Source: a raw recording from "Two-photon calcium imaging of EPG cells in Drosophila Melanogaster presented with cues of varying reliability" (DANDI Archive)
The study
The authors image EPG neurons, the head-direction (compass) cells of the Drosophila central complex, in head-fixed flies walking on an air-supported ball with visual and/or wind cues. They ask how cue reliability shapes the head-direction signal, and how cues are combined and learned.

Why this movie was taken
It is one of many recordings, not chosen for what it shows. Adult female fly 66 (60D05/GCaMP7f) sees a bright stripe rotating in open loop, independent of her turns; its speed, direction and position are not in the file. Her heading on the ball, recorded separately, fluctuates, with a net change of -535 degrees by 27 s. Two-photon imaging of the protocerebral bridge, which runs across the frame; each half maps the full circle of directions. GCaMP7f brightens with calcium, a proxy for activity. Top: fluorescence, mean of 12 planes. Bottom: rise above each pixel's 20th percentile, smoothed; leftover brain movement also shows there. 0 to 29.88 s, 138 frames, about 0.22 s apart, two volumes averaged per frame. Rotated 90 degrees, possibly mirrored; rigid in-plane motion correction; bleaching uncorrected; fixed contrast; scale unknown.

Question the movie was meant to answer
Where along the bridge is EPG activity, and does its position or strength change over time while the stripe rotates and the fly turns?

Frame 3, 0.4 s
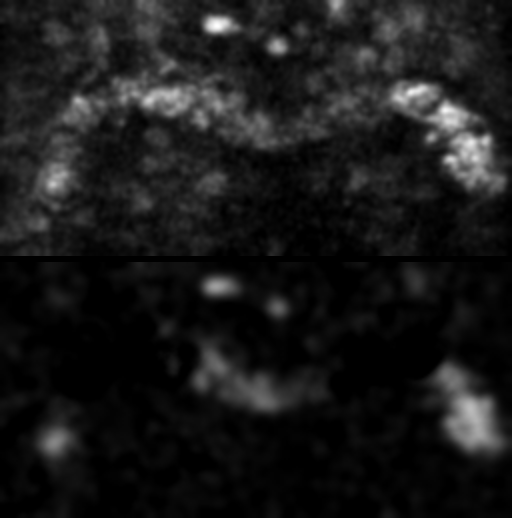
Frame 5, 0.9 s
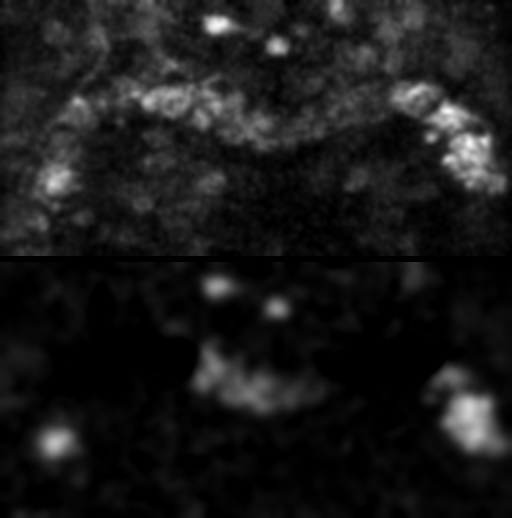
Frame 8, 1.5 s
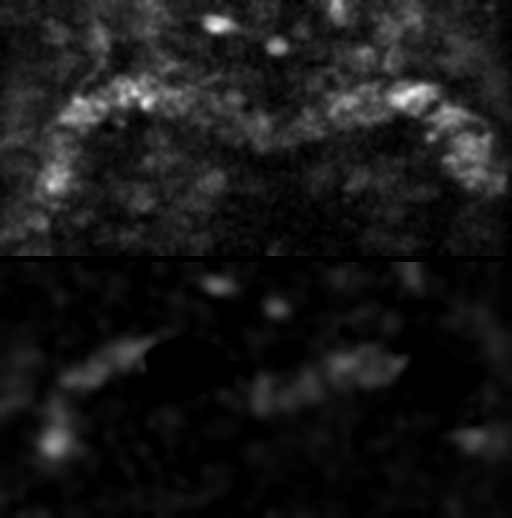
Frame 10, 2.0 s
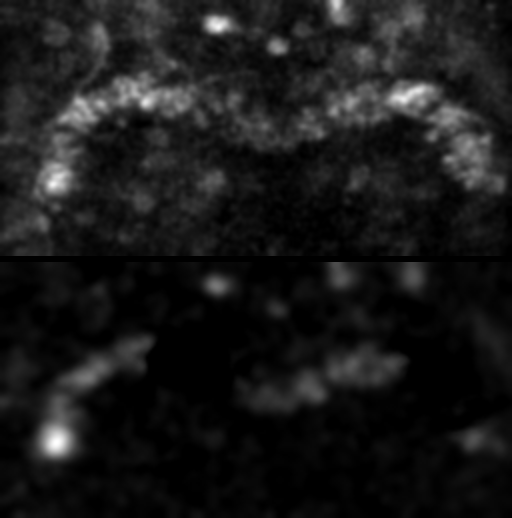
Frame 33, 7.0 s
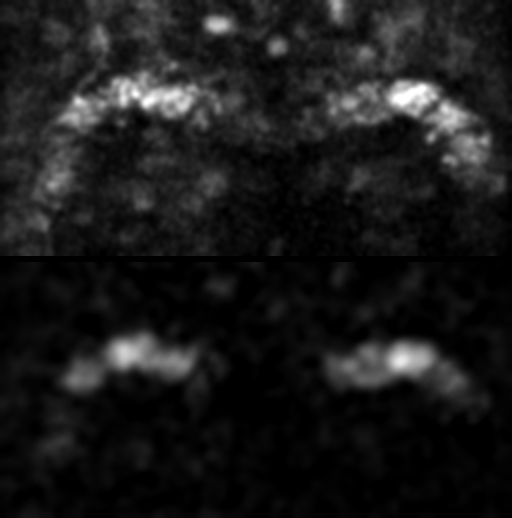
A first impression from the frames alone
Structures outside the bridge seem tuned to different bump positions. Seen: the round pair near the midline is bright in the rise panel at 0.4-0.9, 17.9, 23.8 and 25.5 s, when the bump is in the first half's medial and the other half's lateral glomeruli. The top-edge spot is prominent at 10.0, 15.3, 16.1 and 16.4 s, when the tip and midline are active. The process above the outer arm appears at 9.4, 10.9, 18.8, 26.4 and 28.1 s, when the outer or middle arm is active. Inference: these may be EPG cell bodies or primary neurites carrying their own heading signal. If so, earlier readings of them as motion or stray spots are incomplete. Established: EPG somata lie in the cortex near the bridge. The match is not perfect, since the pair is weak at some medial positions, and depth motion linked to behaviour is a serious alternative.

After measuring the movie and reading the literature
Spots beside the fly's compass echo its heading
In one fly, three bright spots and a process outside the compass structure brighten at different positions of the compass activity, most clearly in two spots whose signal looks like that activity averaged over about the last second; they are probably, but not provably, cell bodies of compass neurons.

EPG neurons are the fly's compass. Their terminals fill the protocerebral bridge, where a bump of activity shifts with heading, once in each half. Their cell bodies lie outside and are usually masked away. The first reader suspected that bright structures outside the bridge follow the bump.

Three tests could not be run: no calcium-insensitive channel, no single planes, no tracing to glomeruli. Cell identity and depth motion therefore stay open.

What is seen: all four named structures are tuned to the bump, which I took from the bridge alone. Two spots near the midline share a preferred position; the top-edge spot and the outer process prefer others. Each has a matching site in both bridge halves, as a single compass cell should. Among 12 spots chosen blindly from the average image, the four that were tuned and slow were exactly these.

Timing is the surprise. The current bump explains 47% and 35% of the midline pair; averaging the bump over about the preceding second raises this to 88% and 80%. Time-reversed averaging or a plain delay does worse. For the top spot the gain is smaller, and a plain delay does nearly as well. For the process the evidence is weakest: displacement explains 32% and ball heading 34% against 48% for the bump. Bridge patches predicted from the opposite half show no such lag (18 of 18, median 0 s), so the slowness is not built into the method.

The projection mixes 12 planes, so overlapping light could add to any spot; surrounding rings do show some bump-related signal, most near the top spot. That would be prompt rather than slow, so it does not explain the pair. Averaging two volumes spans about 0.2 s, too short. Saturation is negligible. The excerpt is 30 s, hence few bump cycles.

In five other flies 22 of 60 blind spots were tuned and 14 both tuned and slow, so most are not; four flies have clear cases, while in fly 64 the bump moved too little to decide. One untuned spot in the main movie and 44 of 72 blind spots overall count as negatives.

I infer that the midline pair, and probably the top spot, are EPG cell bodies, slowed by calcium clearance, buffering or indicator kinetics. The cause was not tested. The source paper describes analysing only the bridge. The nearest paper opened shows prolonged calcium in Kenyon-cell bodies; what is left as new is the same kind of lag at putative compass cells. The literature search was limited.

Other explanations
1. Brain motion. Against: three distinct phases; A, B centroid sd about 0.3 px; six displacement regressors explain 16%, 15%, 14% of A, B, T; displacement has no reason to average the past second. For: 32% of P; depth not measurable. About 0.05 for A/B, 0.1 for T, 0.25 for P.
2. Scattered or overlapping bridge light. Against: instantaneous, whereas A and B lag; 64-82 display px from the bridge edge, compact. For: annuli have bump-related fit, 0.52 near T, 0.44 near P. About 0.03 for A/B, 0.1 for T and P.
3. Behaviour. Turn speed/velocity explains 20, 30, 13, 14% and ball heading 6, 4, 7, 34% for A, B, T, P. For P, ball heading is not far below the bump (34 against 48%). About 0.04 for A/B/T, 0.15 for P.
4. Another heading-locked labelled cell type. Not excluded; about 0.1.
5. Slow signals matching by chance. Shift nulls argue against it for A, B, T; P clears its null by less. In other flies some low-R2 passes may be of this kind.

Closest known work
Nearest opened: PMC5960692 (passages read), Drosophila olfactory calcium by compartment; prolonged responses are more frequent in Kenyon-cell somata than in their dendrites. Same: slow somatic calcium in a fly neuron. Differs: odour, not heading.
PMC5440168 (passages read): somatic patch recordings of single P-EN bridge neurons, broadly agreeing with calcium imaging. Differs: other cell type, electrical.
PMC10881393 (passage read): PFL3 somatic recordings; nothing on EPG soma calcium there. PMC12724720 (passages read): EPG imaging and EL recordings; nothing on EPG soma calcium there.
PMC7188892: abstract only, soma tracking. PMC7753972: not in the open collection, unchecked.
Left as new: bump-tuned, about 1 s slower signals at putative EPG cell bodies alongside the bridge.

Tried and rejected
Instantaneous coupling, reversed filter and pure delay, clearly worse for A and B, only slightly for T (delay 0.67 against 0.73). Extra delay on top of the filter: best 0 s for A, B, T, P. Motion regressors; turn speed and heading. My earlier bridge-against-outside tau map is partly circular, since the bump came from the same bridge pixels, and was replaced by the opposite-half control. Eye-picked spots were replaced by blind choice. Untuned: R in the main movie; six other ROIs there (p 0.06-1.0); 44 of 72 blind spots over six movies did not reach p<=0.01. Tau at 3 s (fly 63 and others) was not interpreted, being at the search limit.

